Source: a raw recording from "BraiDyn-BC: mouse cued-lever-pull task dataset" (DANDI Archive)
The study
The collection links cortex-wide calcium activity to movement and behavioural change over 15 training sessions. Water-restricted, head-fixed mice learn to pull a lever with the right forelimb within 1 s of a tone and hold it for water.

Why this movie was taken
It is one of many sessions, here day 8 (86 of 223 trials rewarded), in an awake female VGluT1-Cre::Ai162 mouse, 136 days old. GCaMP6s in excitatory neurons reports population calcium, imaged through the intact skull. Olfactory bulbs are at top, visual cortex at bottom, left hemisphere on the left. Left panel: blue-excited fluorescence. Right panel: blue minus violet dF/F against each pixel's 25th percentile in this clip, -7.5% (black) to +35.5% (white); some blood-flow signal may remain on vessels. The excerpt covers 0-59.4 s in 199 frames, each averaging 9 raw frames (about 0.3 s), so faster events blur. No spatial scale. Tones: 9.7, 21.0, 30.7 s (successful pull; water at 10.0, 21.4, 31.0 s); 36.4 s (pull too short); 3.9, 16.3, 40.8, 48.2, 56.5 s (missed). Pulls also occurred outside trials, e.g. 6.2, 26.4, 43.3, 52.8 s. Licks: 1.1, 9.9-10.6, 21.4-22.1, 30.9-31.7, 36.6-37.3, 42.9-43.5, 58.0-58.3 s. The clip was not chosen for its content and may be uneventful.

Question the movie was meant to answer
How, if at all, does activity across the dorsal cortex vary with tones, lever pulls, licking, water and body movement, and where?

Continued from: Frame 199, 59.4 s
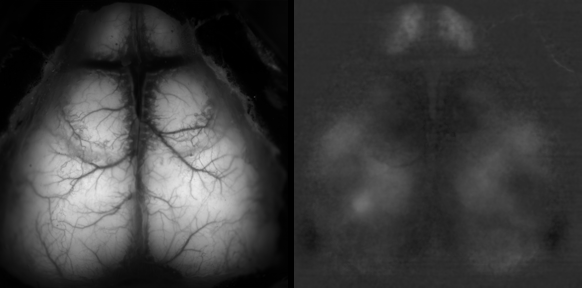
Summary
Excitatory neurons across the mouse's dorsal cortex kept moving together between high and low calcium, but different areas led at different times. Around the rewarded pulls (10.0, 21.4 and 31.0 s), calcium rose on both sides in frontal and anterolateral cortex, probably mouth-forelimb sensorimotor areas. The probable hindlimb-trunk pair then became prominent as medial frontal activity fell, perhaps reflecting posture or body feedback. Similar sequences followed the short pull (36.9-37.8 s) and out-of-trial pulling with licking but no water (42.9-44.1, 58.2-58.8 s).

The order was not fixed: the burst rising from 25.2 s was mainly somatosensory before the 25.8 and 26.4 s pulls, and a sustained bout at 48.6-51.6 s had no listed pull or lick, though body movement was high. Bouts usually ended with widespread dimming, often frontal first, probably as firing fell; the violet-excited signal suggests blood absorption explains few of the lows. The olfactory bulbs often rose late and outlasted the neocortex.

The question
Largely body movement. In 2 s averages, mean cortical activity follows the body-movement sensor (r = 0.88), most in parietal limb-trunk cortex (0.91) and least in frontal cortex (0.34-0.52). The same mouse's day-7 session (0.81) and another mouse (0.88) agree; arousal could drive both. Pulling with licking brings widespread, bilateral activity, first frontal-anterolateral, then parietal (31.2-31.5, 36.9-37.8, 42.9-44.1, 58.2-58.8 s). Water is not required. Licking cannot be isolated, because apart from the single lick at 1.1 s every lick bout overlaps a pull. The 52.8 s pull without licks brought only a modest response. Missed tones had no consistent effect: little lasting activity at 40.8 s, a large bout after 48.2 s. Frontal activity also rose while the body was quiet (18.6, 35.7, 55.8 s). Tone, pull and lick overlap within 0.3 s averages, and bright midline vessels (6.3, 31.2, 36.9, 43.2 s) make some onset sizes uncertain. They brightened under both excitation colours, so lower blood volume is likely; vertical brain movement could add. In other mice, vessel constriction at locomotion onset also raises fluorescence (PMC12119086).

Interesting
1. The olfactory bulbs often brighten as neocortical bouts decay and outlast them (13.8, 33.0, 59.4 s), with or without reward. Their match to the cortex is best about 0.6 s late. The violet-excited signal hardly changes there, which makes blood a weak explanation; sniffing after movement could drive it. I am fairly confident of the lag, not its cause. Recording respiration and blocking the nostrils would test it.

2. Paired medial frontal and lateral patches light up together while limb-trunk areas stay low (6.0, 35.7, 48.0, 54.9 s), sometimes with a quiet body. In other mice, whisking without walking engages barrel and retrosplenial cortex (PMC11136495), so this may be a whisker motor-sensory network; the recurrence is clear, its identity a guess. Whisker video, atlas registration and whisker stimulation or trimming would test it.

3. The right hindlimb-trunk area often outweighs the left around right-forelimb pulls (32.4, 44.1 s), and did so for ten of twelve pulls checked in this mouse's day-7 session. Yet the left dominated at 26.7 and 37.8 s, so uneven skull clarity alone cannot explain it. Left-sided bracing is a low-confidence guess. Paw-force sensors, with training switched to the left forelimb, would show whether the bias reverses.

